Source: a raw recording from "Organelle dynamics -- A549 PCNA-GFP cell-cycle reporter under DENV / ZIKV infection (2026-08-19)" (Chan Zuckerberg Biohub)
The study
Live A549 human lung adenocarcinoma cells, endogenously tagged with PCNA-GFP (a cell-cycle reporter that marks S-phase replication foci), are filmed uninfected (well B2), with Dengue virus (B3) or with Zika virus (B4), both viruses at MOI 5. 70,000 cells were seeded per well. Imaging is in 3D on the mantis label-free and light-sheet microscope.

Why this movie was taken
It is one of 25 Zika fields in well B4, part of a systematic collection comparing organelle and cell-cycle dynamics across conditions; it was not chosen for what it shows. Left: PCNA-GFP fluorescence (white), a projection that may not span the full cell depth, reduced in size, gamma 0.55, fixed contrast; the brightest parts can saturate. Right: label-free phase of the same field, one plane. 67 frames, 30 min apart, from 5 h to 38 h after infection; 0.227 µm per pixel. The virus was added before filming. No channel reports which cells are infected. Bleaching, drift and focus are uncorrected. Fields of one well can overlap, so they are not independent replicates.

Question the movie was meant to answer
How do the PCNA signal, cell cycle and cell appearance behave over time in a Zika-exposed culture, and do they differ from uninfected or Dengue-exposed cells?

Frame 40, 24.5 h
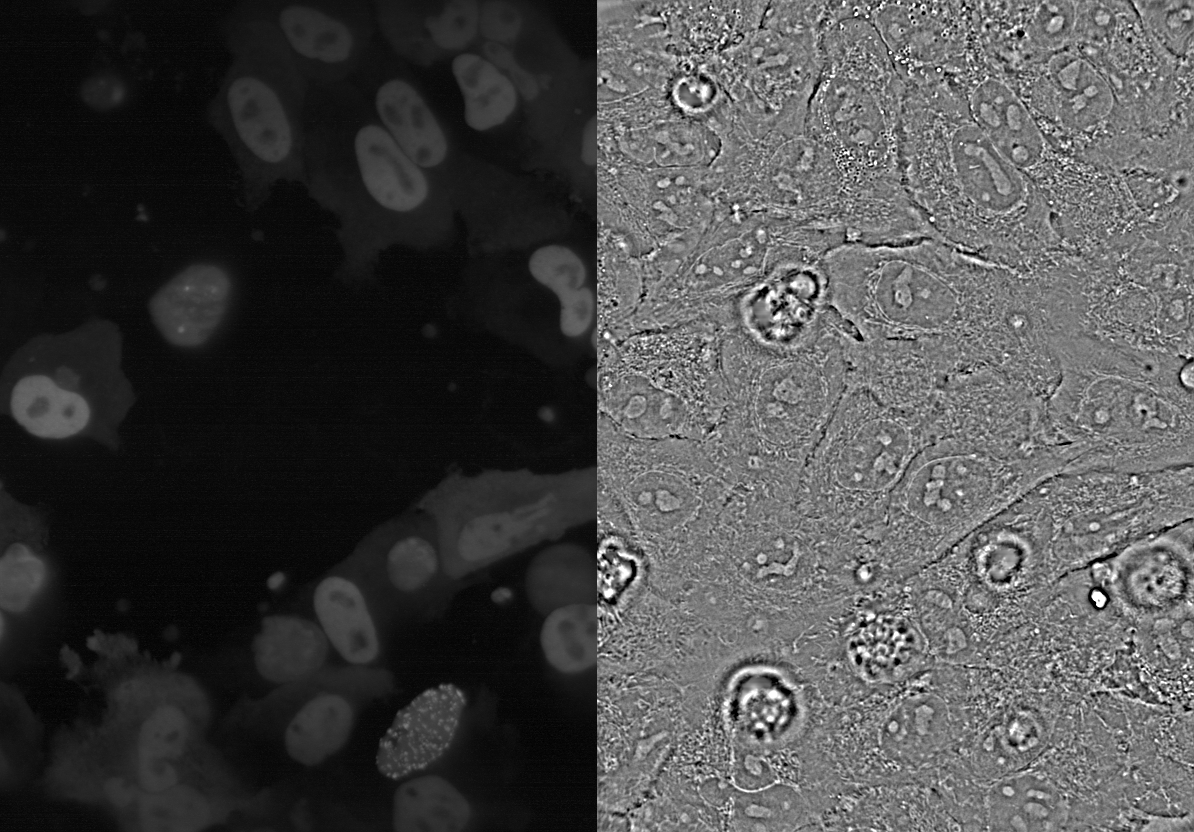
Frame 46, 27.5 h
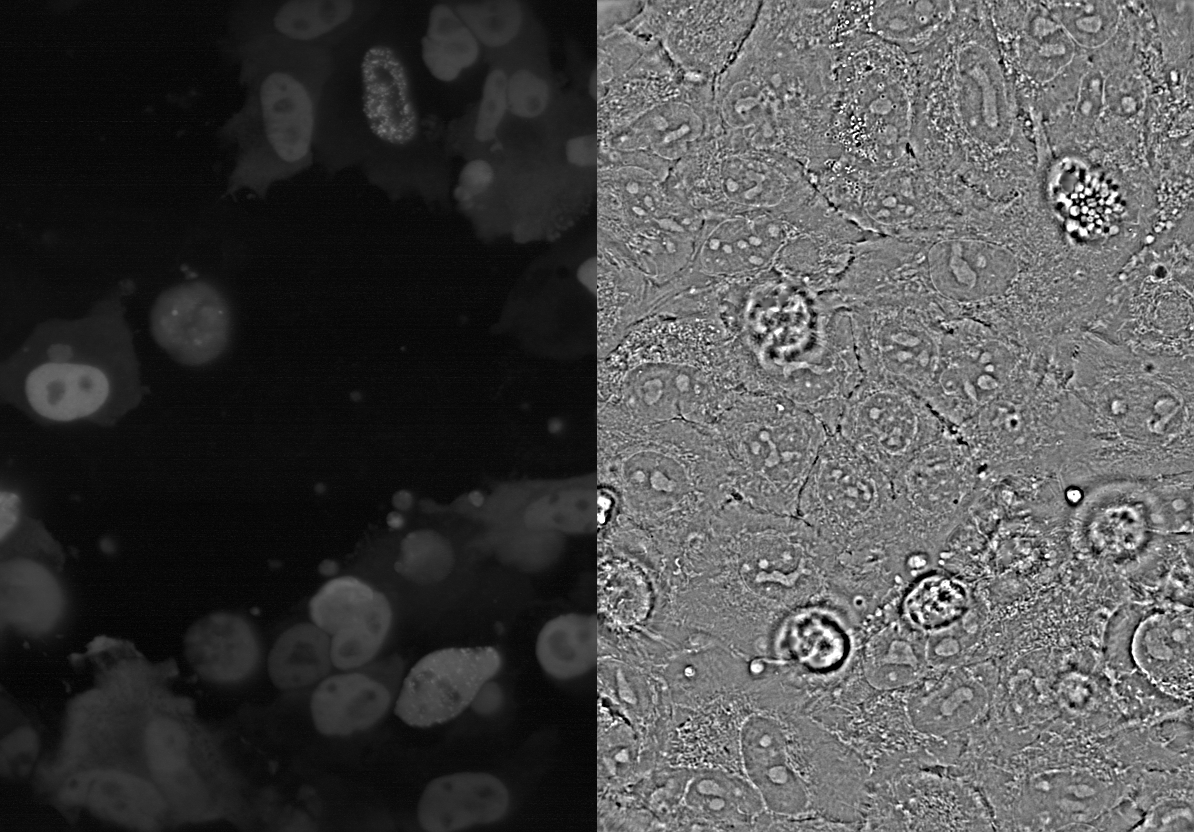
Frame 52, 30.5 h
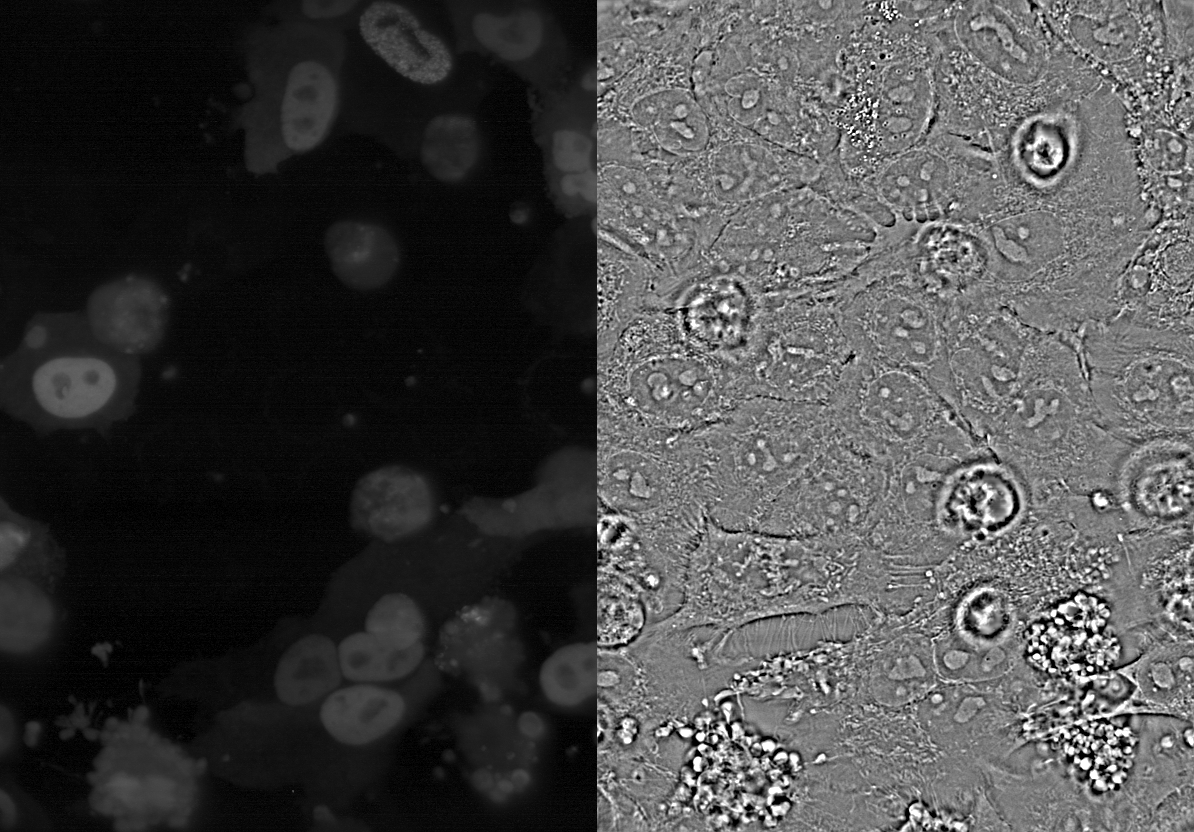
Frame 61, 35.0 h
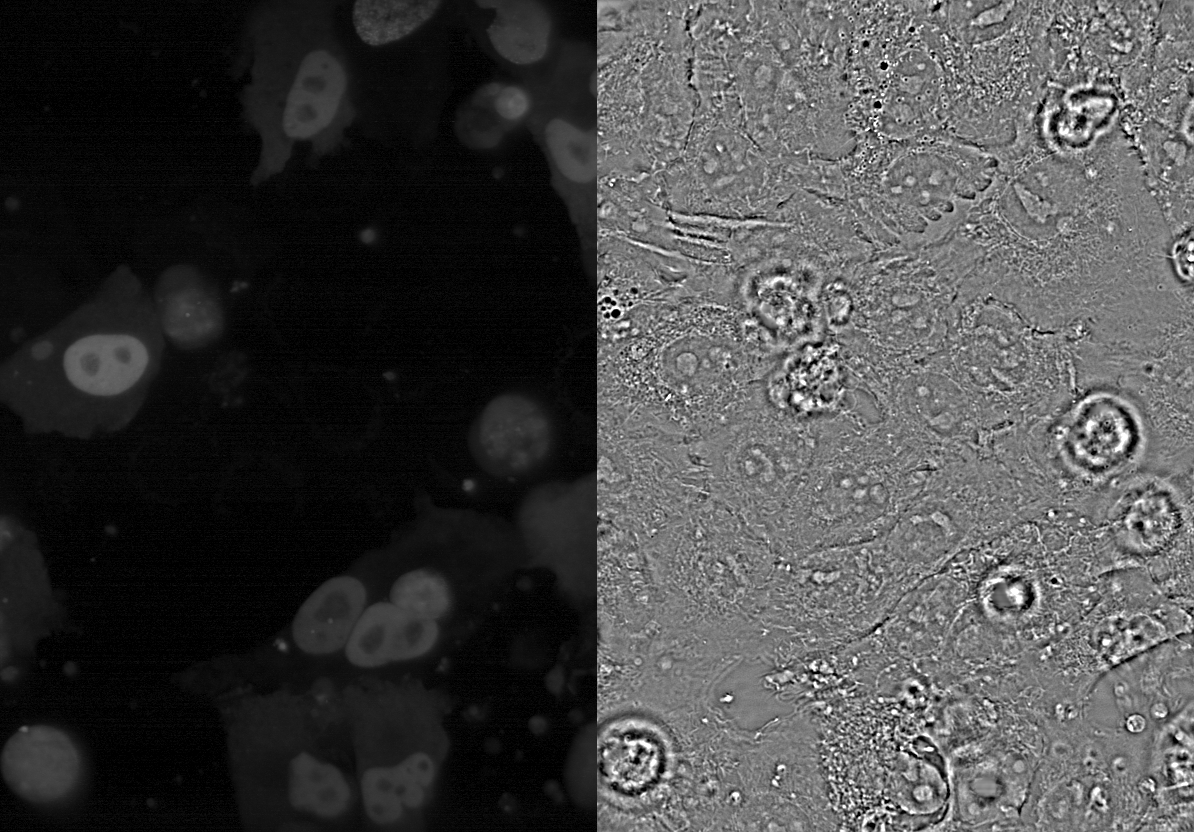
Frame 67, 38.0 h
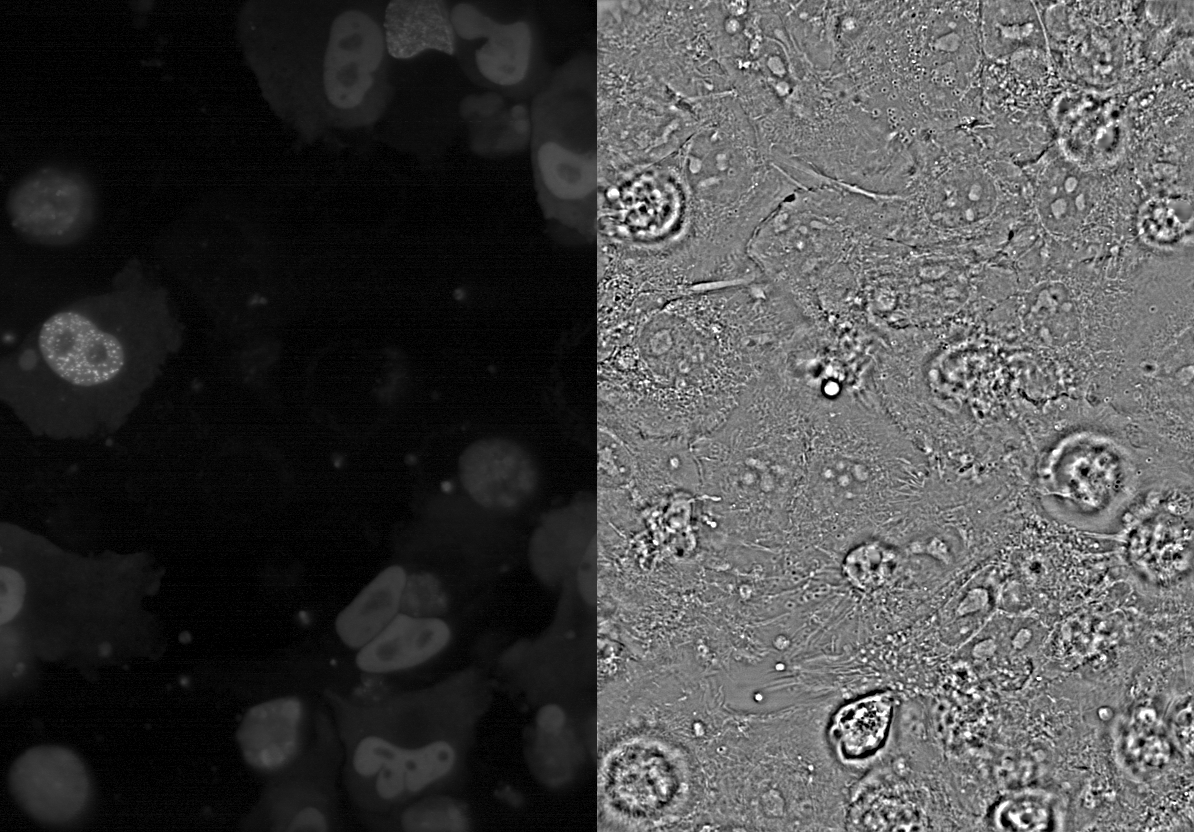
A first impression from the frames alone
Possible second case of both sisters dying together about 4-5 h after birth. Seen: a large reporter-poor cell retracts around condensed chromosomes at 30.5-31 h and flattens into two lobes by 31.5-32 h. At 36 h two small, spiky, contracted bodies appear together on either side of that site, and both remain there to 38 h. The notes counted these as separate collapses. Inference: they may be the two daughters. If so, this repeats the earlier pair, born near 18.5 h and both probably dead by 23.5 h, with a similar delay. A repeated, sister-matched delay would mean that passing through mitosis while infected passes on a lethal state (mitotic damage, shared viral load, or inherited pro-apoptotic proteins), rather than death striking cells at random. Sister-correlated death timing is known in other stressed cultures, but a fixed delay after mitosis in Zika-exposed cells would be useful to establish.

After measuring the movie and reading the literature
Two sister cells collapse half an hour apart
In a Zika-exposed culture one cell divided and both daughters collapsed about four hours later, half an hour apart, but this close timing was seen in only 1 of 4 later divisions followed in the field, one or both daughters survived in 2 of the 4, and unrelated neighbours also died together, so a fixed death clock set by division is not supported.

First, what is missing: sister fates were not scored in mock, Dengue or the second Zika field, and sisters were not compared with distance-matched neighbours. Specificity to virus and any mechanism are therefore untested.

The lineage itself holds. A large reporter-poor cell loses its nucleoli at 30 h, retracts while staying flat at 30.5-31 h, and shows two lobes at 31.5 h. Both daughters can be followed every half hour. The left one collapses at 35.5 h with the right nucleus still intact; the right one follows at 36 h. Local phase contrast roughly doubles at each site in those frames, while a neighbouring nucleus stays flat. Birth to collapse is about 4 and 4.5 h. Death is inferred: neither respreads by 38 h, but blebbing cells can recover here.

The projection cannot have made this, because the event is read in a single phase plane. A single plane can lose a body by focus and 30 min sampling limits the timing, but retraction fibres and lasting contraction argue against a focus change. Automatic registration gave a 19 px shift between 35 and 35.5 h; fixed landmarks do not show it.

The earlier pair holds in part. Fluorescence shows that one conspicuous body at 21.5-22.5 h comes from a horseshoe-nucleus bystander; the daughters born at 18.5 h collapse at 21.5 h and probably 23.5 h.

A fixed delay does not hold. Of four later divisions followed in this field, both daughters collapsed in two, within half an hour of each other in only one; one pair was discordant (one dead after about 7 h, one alive at 38 h) and one pair survived at least 11 h. Two unrelated neighbours also fragmented in the same frame at 30 h. The 3% chance figure is rough and post hoc. In the one other Zika field scored, one probable pair died 3.5 and about 5 h after birth and another pair was not seen to die together. Dense bodies were most numerous in the Dengue field. All Zika fields are from one well and no channel marks infected cells.

Sister resemblance in death is known: A549 sisters under a toxin tend to die alike (PMC6039982), and sister apoptosis times correlate beyond proximity in cisplatin-treated HCT116 (PMC6299096). What is left is one well-tracked example in a Zika-exposed well. The reading I keep is ordinary sister resemblance or coincidence amid late mortality. The archive's lineage graphs could decide between them.

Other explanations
1) Coincidence or local shared stress in a field with many late deaths: about 30%. For: non-sister neighbours at f51; a bystander died next to the earlier pair; post hoc selection. Against: the weak 3% estimate. The deciding test, sister versus distance-matched neighbours across fields, was not run.
2) Passage through mitosis, or damage in it, commits both daughters to die after 3-5 h (the reader's idea): about 12%. For: the focal mother divided flat with an irregular chromosome mass, and a nucleolus is hardly visible in the left daughter; 3 pairs in 2 fields with 3-5.5 h delays. Against: two similar flat mitoses at f42-44 gave daughters living 7 to at least 11 h (3 of 4 daughters alive at the end); divisions at 5-7 h gave nuclei still intact about 6 h later in fixed windows (not individually tracked).
3) Bodies from unrelated cells: about 5%.
4) Temporary blebbing: occurs here (a cell blebs f8-14 and respreads); about 10-15% for one or both, since the movie ends 2-2.5 h later.
5) Focus, drift or repeated frames: about 2%; see observation details for the failed f61-62 registration.

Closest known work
Nearest: PMC6039982 (opened, passages), the same A549 line under yessotoxin; sister cells tend to die by similar modality and pedigree trees correlate. Same: A549, sister-correlated death. Differs: toxin, modality rather than interval.
PMC6299096 (opened, passages): HCT116 under cisplatin; sister apoptosis times rho about 0.64 in 93 pairs, and unrelated cells at similar distances lack the similarity. Same: sister death timing. Differs: drug, cell line, and it has the distance control missing here.
PMC5180086 (abstract only): Zika, mitosis abnormalities and apoptosis in human neural progenitors; no sister timing in the abstract.
PMC6303304 (abstract only): sister correlations in division and apoptosis after chemotherapy.
Left as new: only an anecdotal example in a Zika-exposed well.

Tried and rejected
Automatic dense-body detection over-detects granular edges and splits tracks, so it only found events to look at. Long-lived dense bodies (at least 4 frames, area over 1500 px): Zika 37, 40, 43; Dengue 56; mock 2 and 6; Dengue is the highest, so nothing here is Zika-specific, and baseline phase contrast differs between fields. Rejected: the f34-36 right-hand body as the second daughter of the first pair; a fixed delay (f42 and f44 divisions). Not resolved: daughters of the division near (800,170) at about 25 h; a mitosis f31-32 with a blebbing mass at f35 in field 0070. Sheets for 0119 and the mock fields produced no pictures (limit reached); no Dengue sheet was attempted. Registration at f61-62 gave 19 px, contradicted by landmarks.

